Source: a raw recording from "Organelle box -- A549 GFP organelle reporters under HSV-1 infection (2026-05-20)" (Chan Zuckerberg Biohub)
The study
Live A549 human lung adenocarcinoma cells, each well carrying one GFP-tagged organelle marker, are left uninfected or given mCherry-tagged herpes simplex virus 1 (HSV-1) at MOI 3 and imaged on a spinning-disk confocal every 3 h.

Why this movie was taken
It is one of 16 fields filmed in infected well B5 with the RPL36 (ribosome) marker; 9 fields of uninfected well A5 are the controls. It was not chosen for what it shows. Four panels of one field: top left, GFP-RPL36, the archive's maximum projection, which may not span the cells' depth; top right, label-free phase reconstructed from brightfield, one plane; bottom left, the virus's mCherry, which fills infected cells, one plane; bottom right, Hoechst (DNA), one plane. There are 8 frames, at 0 to 21 h after virus addition, 0.349 µm per pixel. Fluorescence is shown at fixed contrast with gamma 0.7, and the brightest parts can saturate. Bleaching, drift and focus are not corrected. Cells can move, divide or detach unseen between frames. Fields of one well may overlap and are not independent replicates.

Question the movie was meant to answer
Over 21 h after virus is added, what happens, if anything, to the ribosome marker, cell shape, viral mCherry signal and nuclear DNA, and when?

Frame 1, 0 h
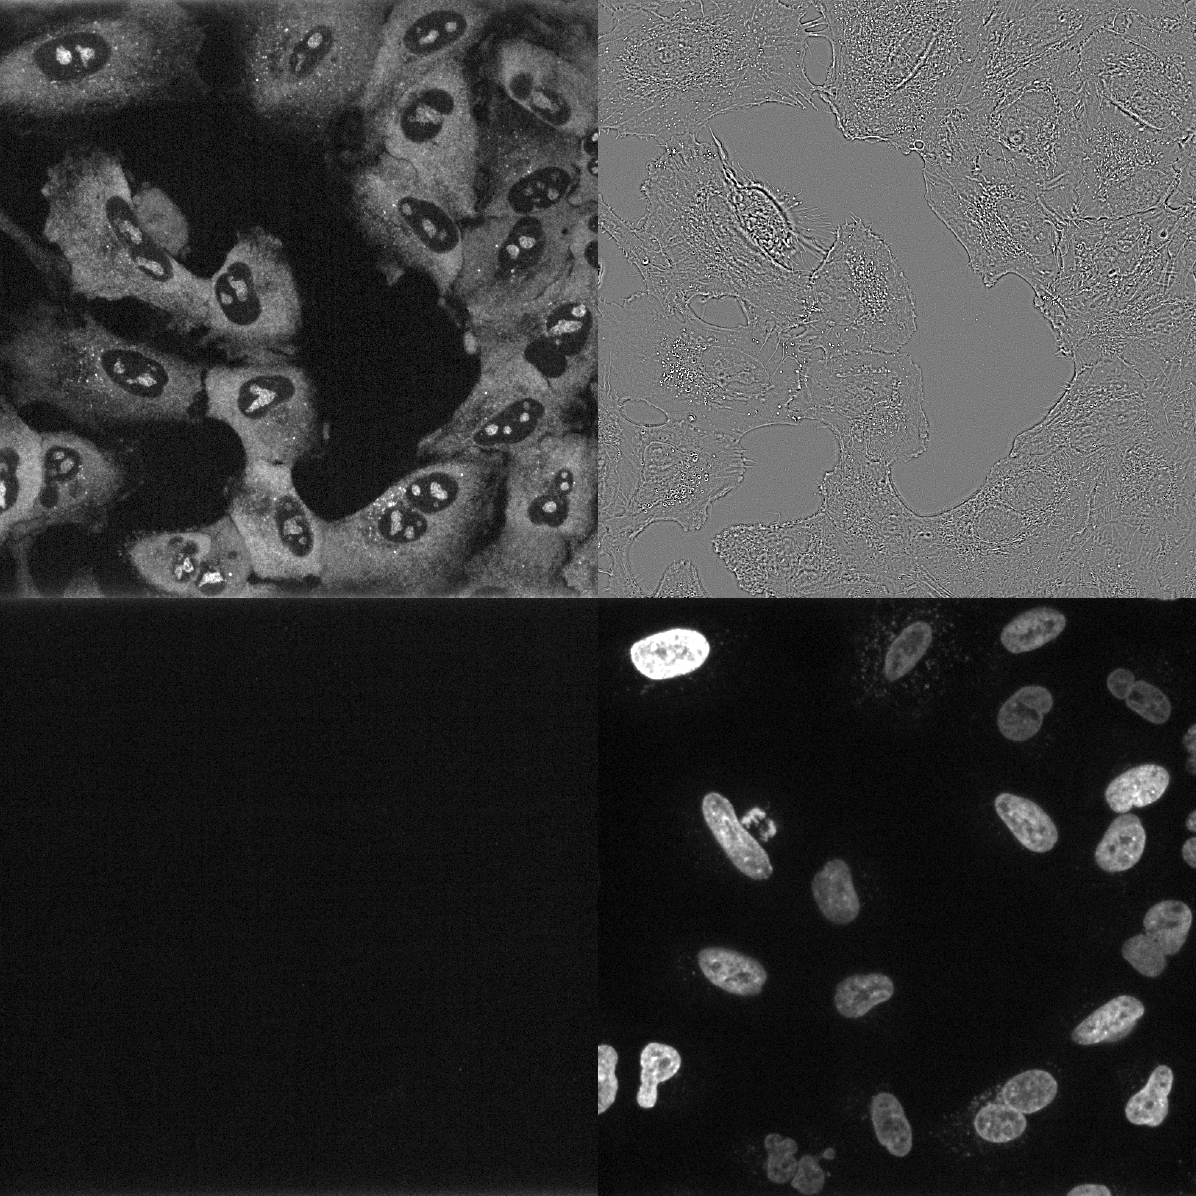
These A549 lung epithelial cells are busy making ribosomes and have not yet visibly responded to HSV-1. RPL36 is a protein of the large ribosomal subunit. It is made in the cytoplasm, imported into the nucleus and assembled with rRNA in nucleoli, and the finished subunits are exported for translation. GFP-RPL36 shows both ends of that route: bright, irregular nucleoli inside a dark nucleoplasm, and a diffuse cytoplasmic pool, as expected if subunits leave the nucleus quickly.

HSV-1 needs this machinery, because it carries no ribosomes. In other work, its DNA enters the nucleus, builds replication compartments that push host chromatin outward, and disturbs nucleoli, while viral proteins degrade host mRNA. The experiment asks whether the ribosome marker, cell shape and DNA change as viral mCherry appears.

At 0 h mCherry is at background, so no viral reporter has accumulated; this does not show whether particles have already bound or entered. The cells are flat and spread, joined in an incomplete sheet around open gaps. Hoechst fills mostly smooth oval nuclei with dark holes that match nucleoli, although several are lobed or multipart, so irregular nuclei predate infection. One rounded cell has ring-like condensed chromosomes and retraction fibres, probably in prometaphase, so at least some cells are cycling.

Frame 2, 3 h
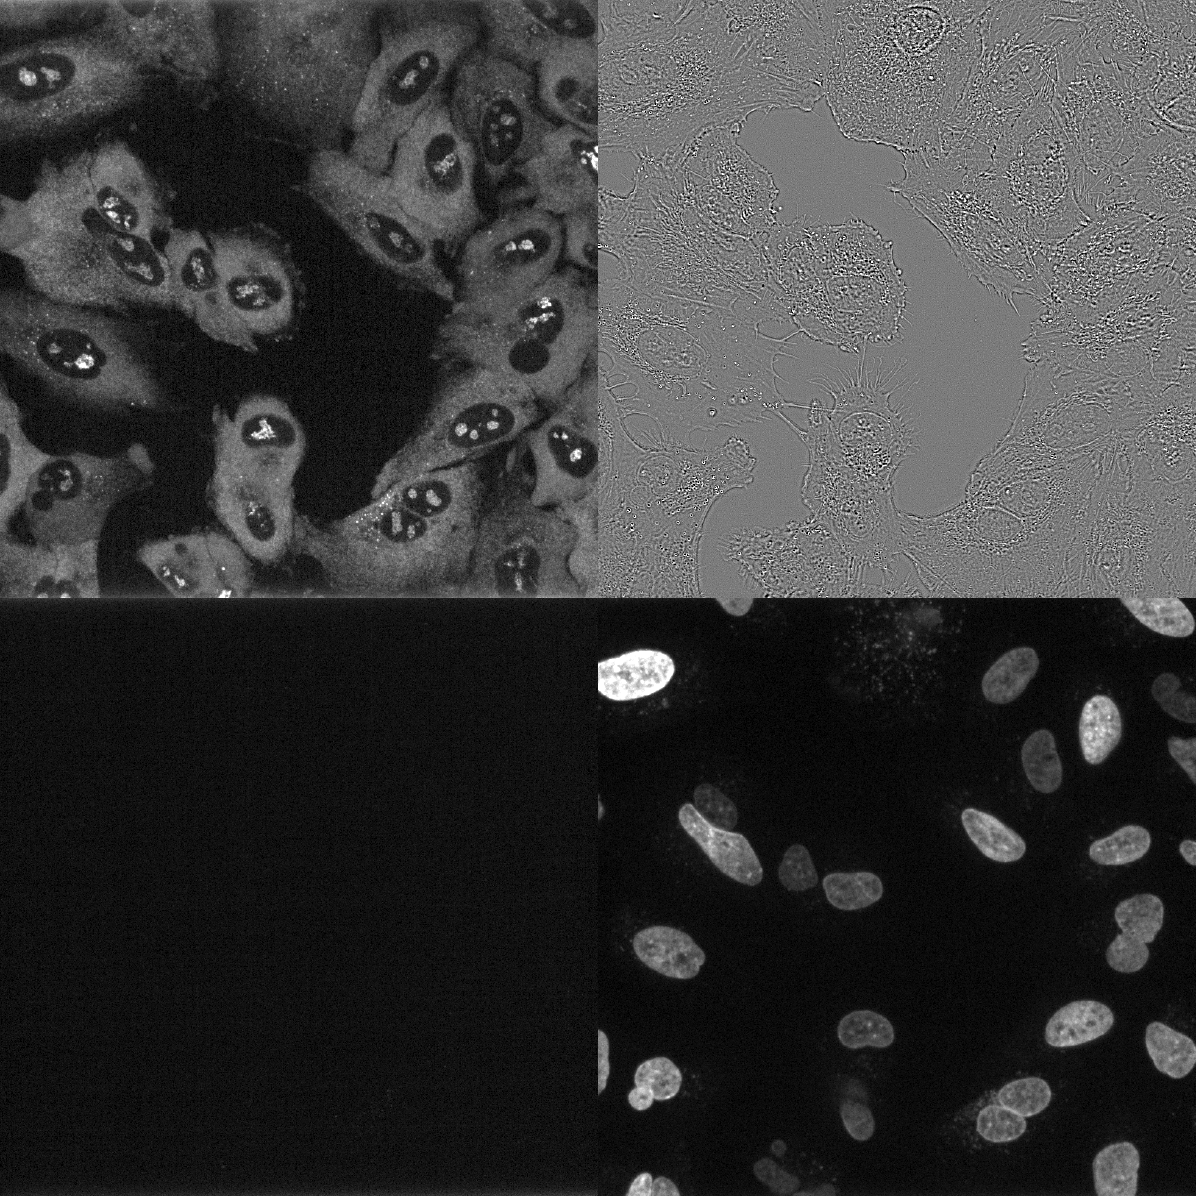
The cells are still dividing, moving and making ribosomes, and no viral reporter protein has accumulated. The prometaphase cell has probably completed mitosis: its condensed chromosomes are gone, and two small, Hoechst-dim nuclei now flank the spot, one beside the elongated nucleus and one nearer the gap. Both contain GFP-RPL36-labelled nucleoli, so if they are the daughters, they have rebuilt nuclei and resumed ribosome assembly within 3 h.

At the gap edge, cells rearrange. The lower pair has pulled away from its upper neighbours, leaving thin, probably retraction, fibres, while a cell across the gap has extended into it. This could be ordinary A549 migration rather than early rounding, as the cells remain spread.

Ribosome assembly has not clearly changed. RPL36 has brightened in some nucleoli relative to the cytoplasm and dimmed in others, and nucleoli in uninfected fields shift about as much over the same 3 h. Background mCherry does not rule out entry or early viral transcription. Nuclei show no clear chromatin displacement that would suggest large replication compartments.

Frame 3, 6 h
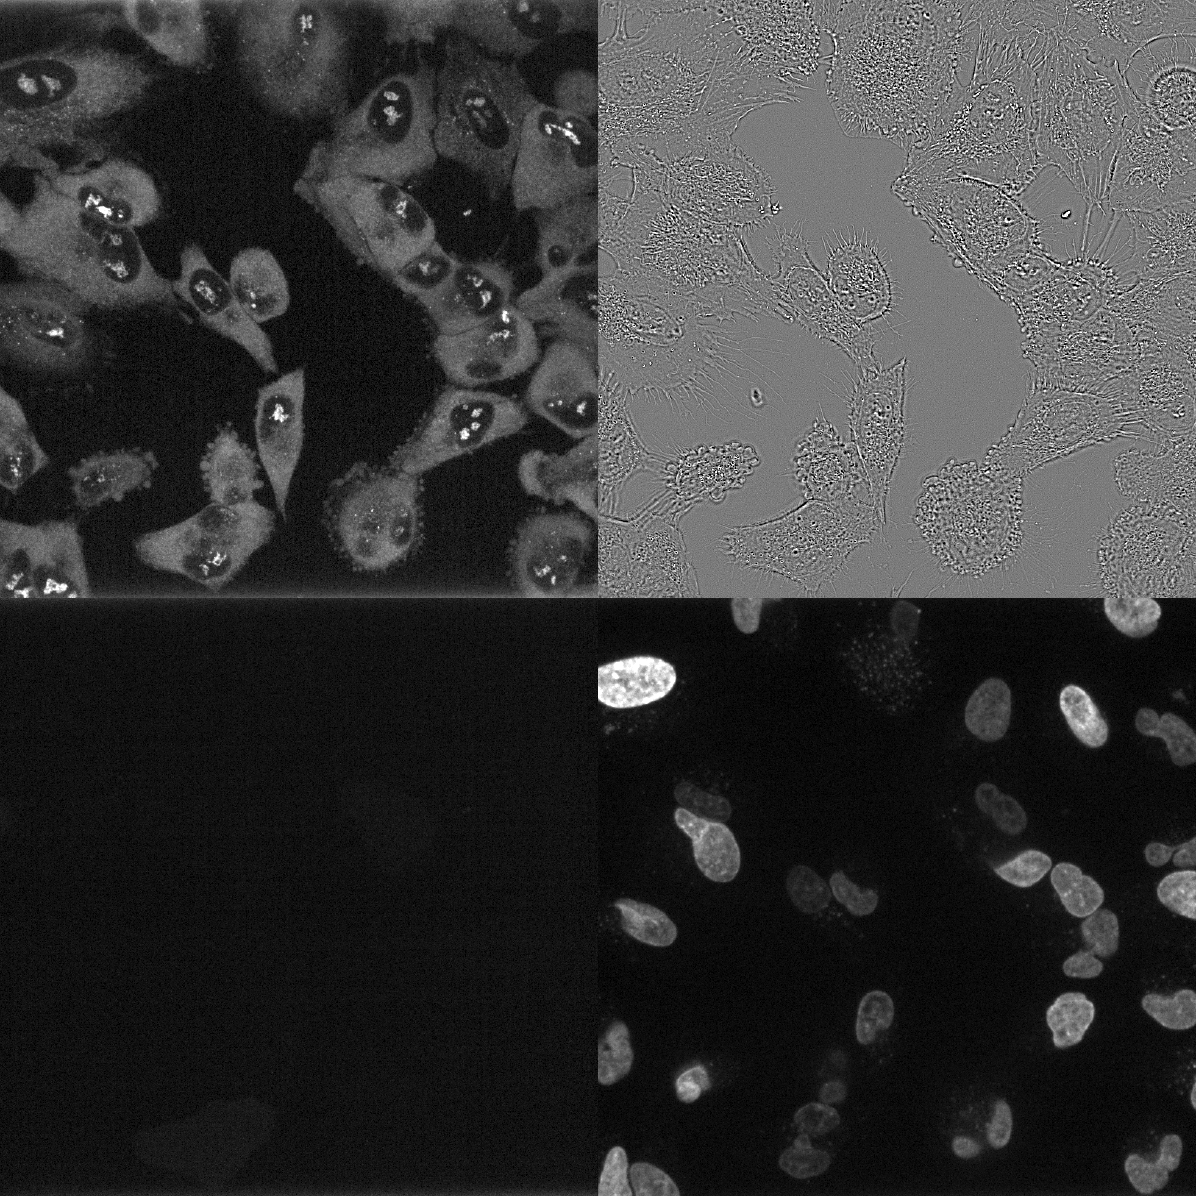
Infection is now probably taking hold: viral mCherry appears for the first time, as the cells lose their spread shape. The reporter faintly fills one whole cell below the gap, with even weaker hints in a few others. That cell's GFP-RPL36 is not unusually bright, which argues against bleed-through.

Many cells have contracted. Beside the gap, one cell is now oval and its partner narrow; they still touch each other but have shrunk back from most other neighbours. Several cells below have drawn in with knobbly, blebbed margins, and withdrawing cells trail retraction fibres. This suggests weakened adhesion and altered actomyosin tension, so the 3 h retraction may have been its start. Uninfected cells keep spreading over the same hours, so contraction probably belongs to infection even though most contracted cells still lack detectable mCherry.

RPL36 is concentrated in bright, compact nucleolar clumps, which fits slowed subunit assembly or export, although thicker cells would also brighten in projection. Several nuclei are newly folded or indented, probably squeezed as their cells contract, but Hoechst shows no clear pushing of chromatin to the rim.

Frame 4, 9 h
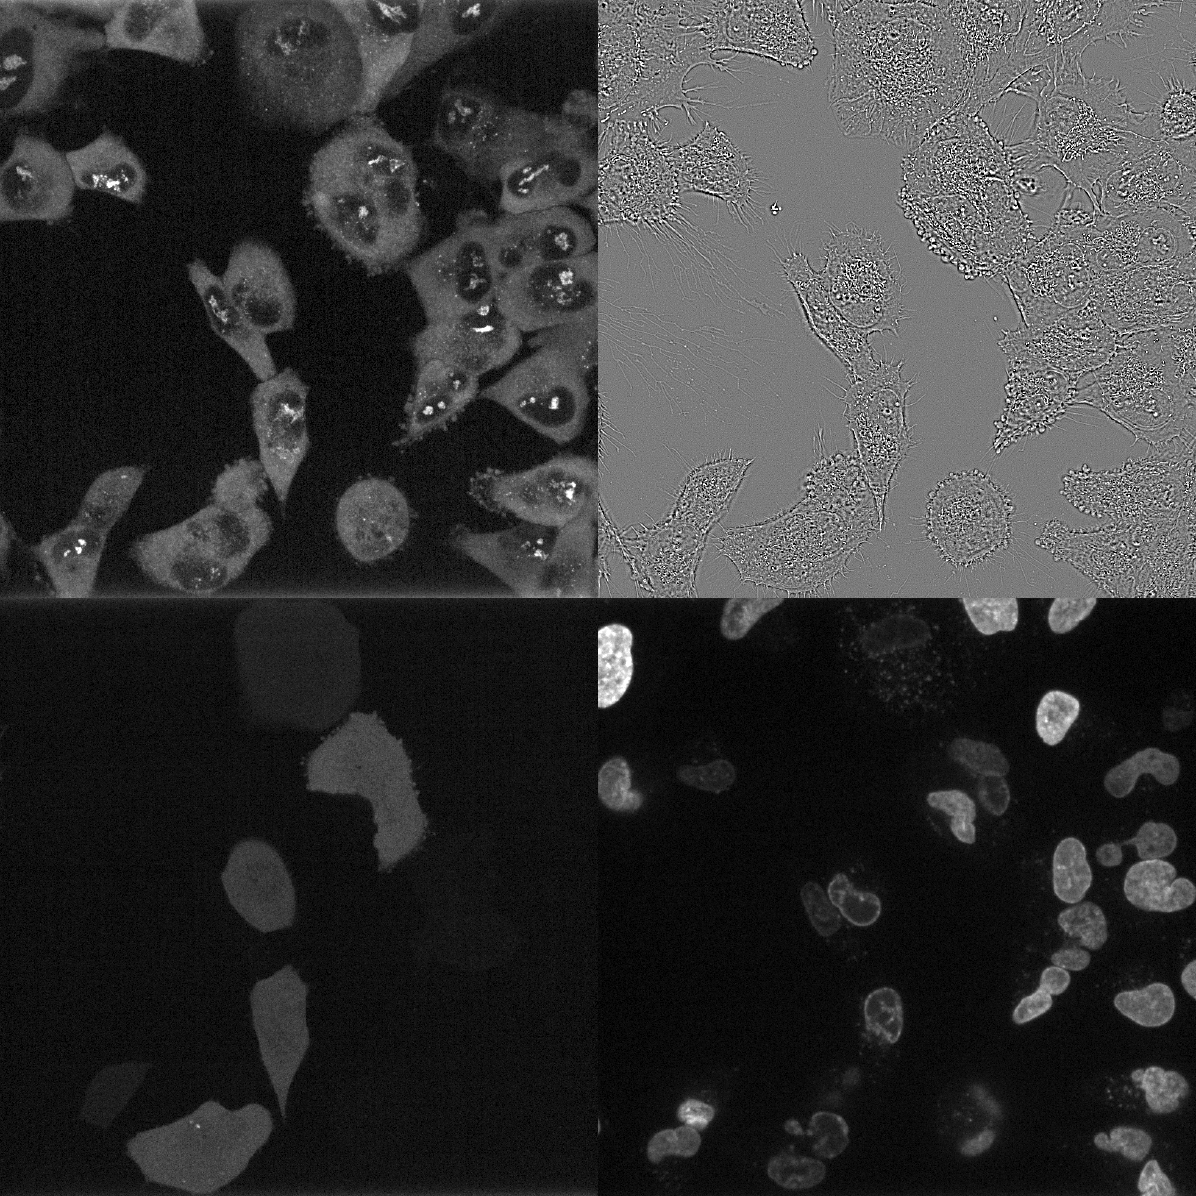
Viral gene expression is now accelerating, and the first nuclei are probably filling with replication compartments. mCherry has risen in the first reporter-positive cell and now also fills the oval member of the gap pair, the spindle cell below it and others. In these two newly positive cells, Hoechst has left much of the nuclear interior and outlines the rim, with internal strands in the spindle cell. This fits viral DNA factories pushing host chromatin outward. The oval cell's narrow neighbour lacks both mCherry and this rim, so the cells are progressing at different rates.

RPL36-labelled nucleoli look dimmer or more broken up in several reporter-positive cells, suggesting disrupted subunit assembly, while many negative cells keep compact, bright ones. This weakens my 6 h suggestion that compact, bright nucleoli marked infection.

Shape does not track mCherry: the spindle cell remains spread, whereas a blebbed, reporter-negative cell has rounded up. Left of the gap, cells have withdrawn or detached, leaving fibres behind.

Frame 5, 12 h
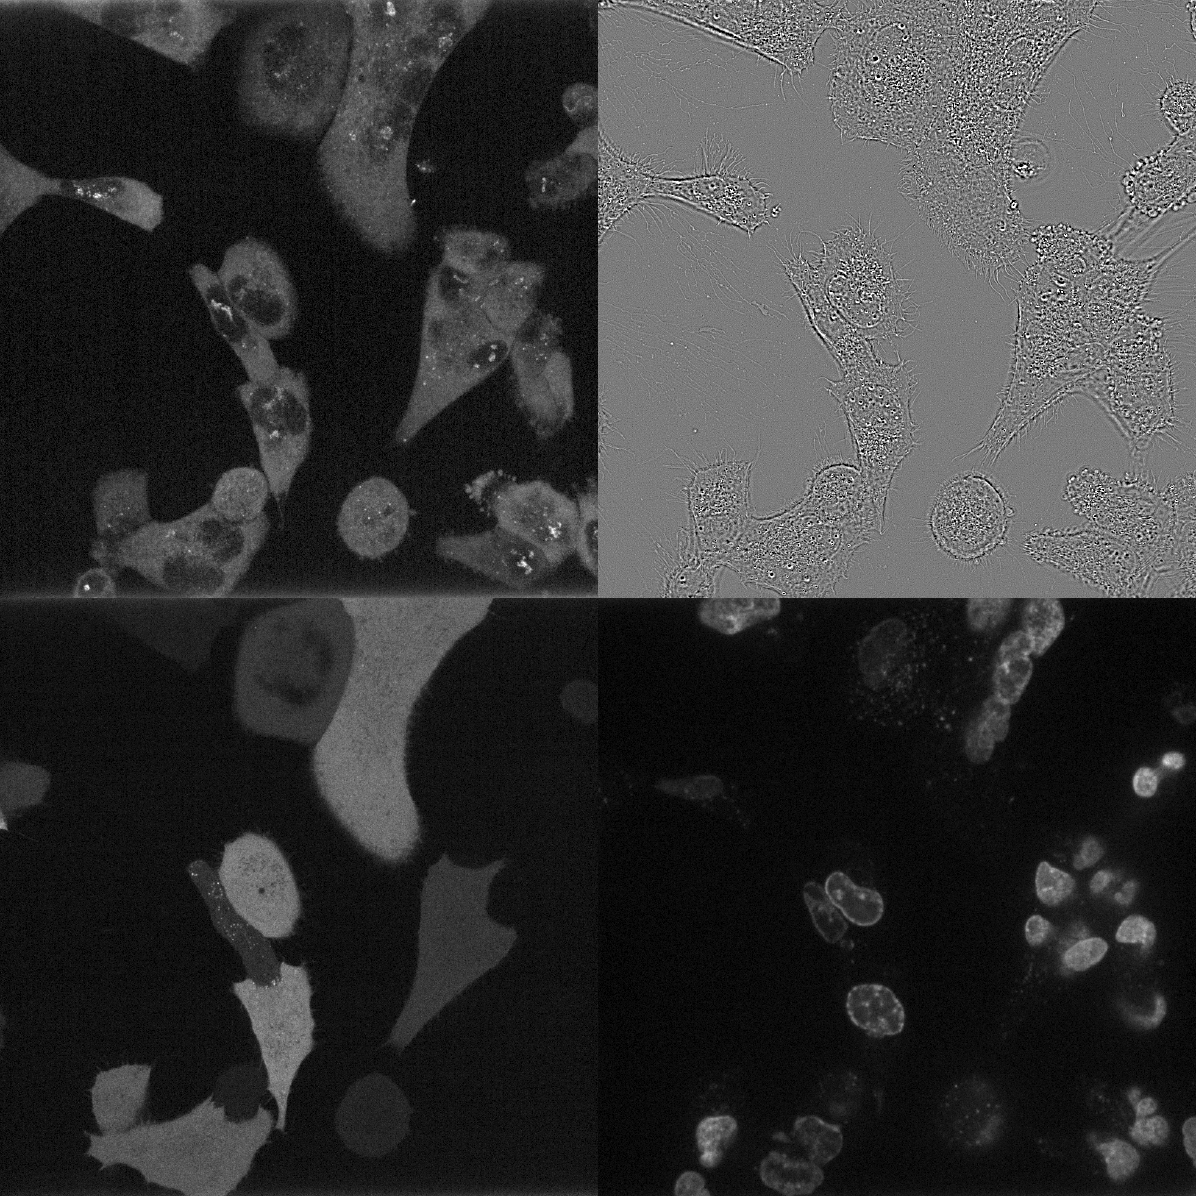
Infection is now spreading into late-responding cells, and infected neighbours have probably begun to fuse. Above the gap, mCherry fills one long, smooth-edged cell body containing a chain of nuclei, where separate cells with unequal reporter lay at 9 h. In the right-hand sheet, which has contracted and broken apart, the one positive body is evenly filled, holds three nuclei and shows no internal RPL36 border, so cells have probably merged there too; its adjoining neighbours stay distinct and negative. HSV-1 glycoproteins can fuse infected cells and mix their cytoplasm, although the fusions themselves fell between frames and close overlap remains possible.

mCherry has risen strongly in the oval and spindle cells, whose nuclei now show sharper Hoechst rims, with scattered chromatin clumps in the spindle cell, supporting expanding replication compartments. The narrow neighbour has just become positive, with mCherry puncta; its nucleus already has a Hoechst rim, yet keeps bright nucleoli. The rounded cell is also weakly positive now, so it rounded before its reporter was detectable.

RPL36 has faded from many nucleoli but stays bright in reporter-negative cells at lower right, fitting infection-linked loss of subunit assembly.

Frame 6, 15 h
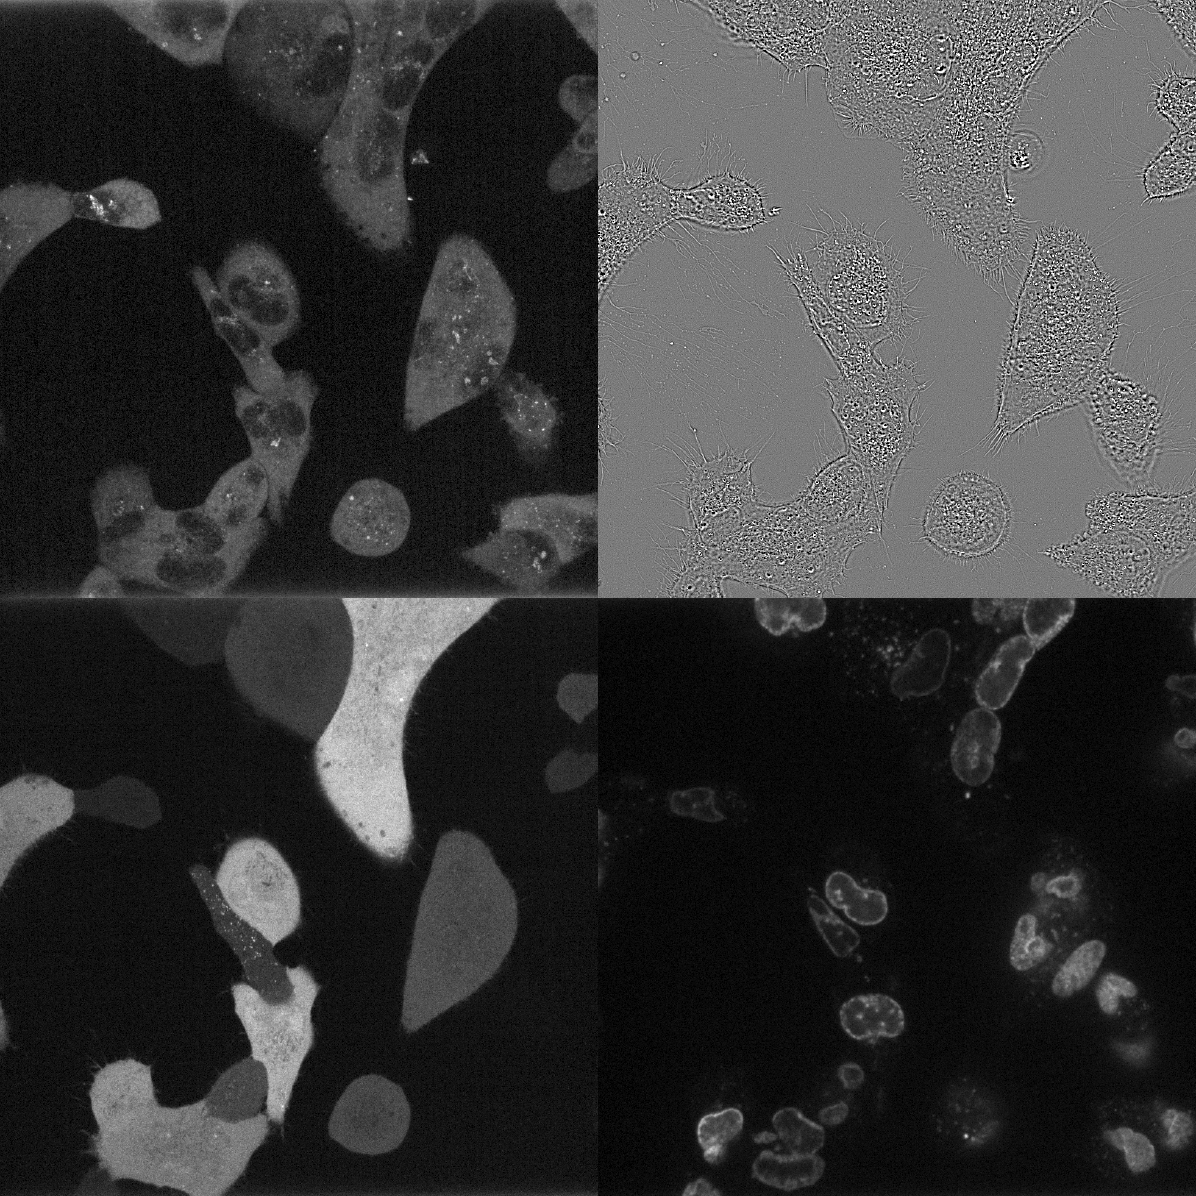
Cell fusion probably continues to spread infected cytoplasm. In the right-hand cluster, the angular reporter-positive body that already held three nuclei at 12 h has become one smooth, evenly filled dome, and the bordered, reporter-negative neighbours above and beside it are no longer separate. The mCherry-filled area grew from about 1,400 to 1,800 µm² while its mean level rose, so expression outpaced any dilution. HSV-1 glycoproteins probably opened the membranes, and cortical tension then rounded the shared outline, though a neighbour could instead have detached. Two lower-left cells that were separated by a gap also appear to have merged, but the narrow cell keeps a sharp mCherry boundary against brighter neighbours, so contact alone is not enough.

In the long syncytium, nuclei have become smoother and mostly hollow with sharp Hoechst rims, consistent with enlarging replication compartments; those in the right-hand syncytium remain more filled and irregular. The narrow cell has lost its bright RPL36 nucleoli despite modest mCherry, while the newly positive cell left of the gap, probably its sister from the earlier mitosis, keeps them. Cytoplasmic RPL36 persists, consistent with existing ribosomes outlasting new assembly. The small rounded lower-left cell has flattened again, so its rounding was not terminal.

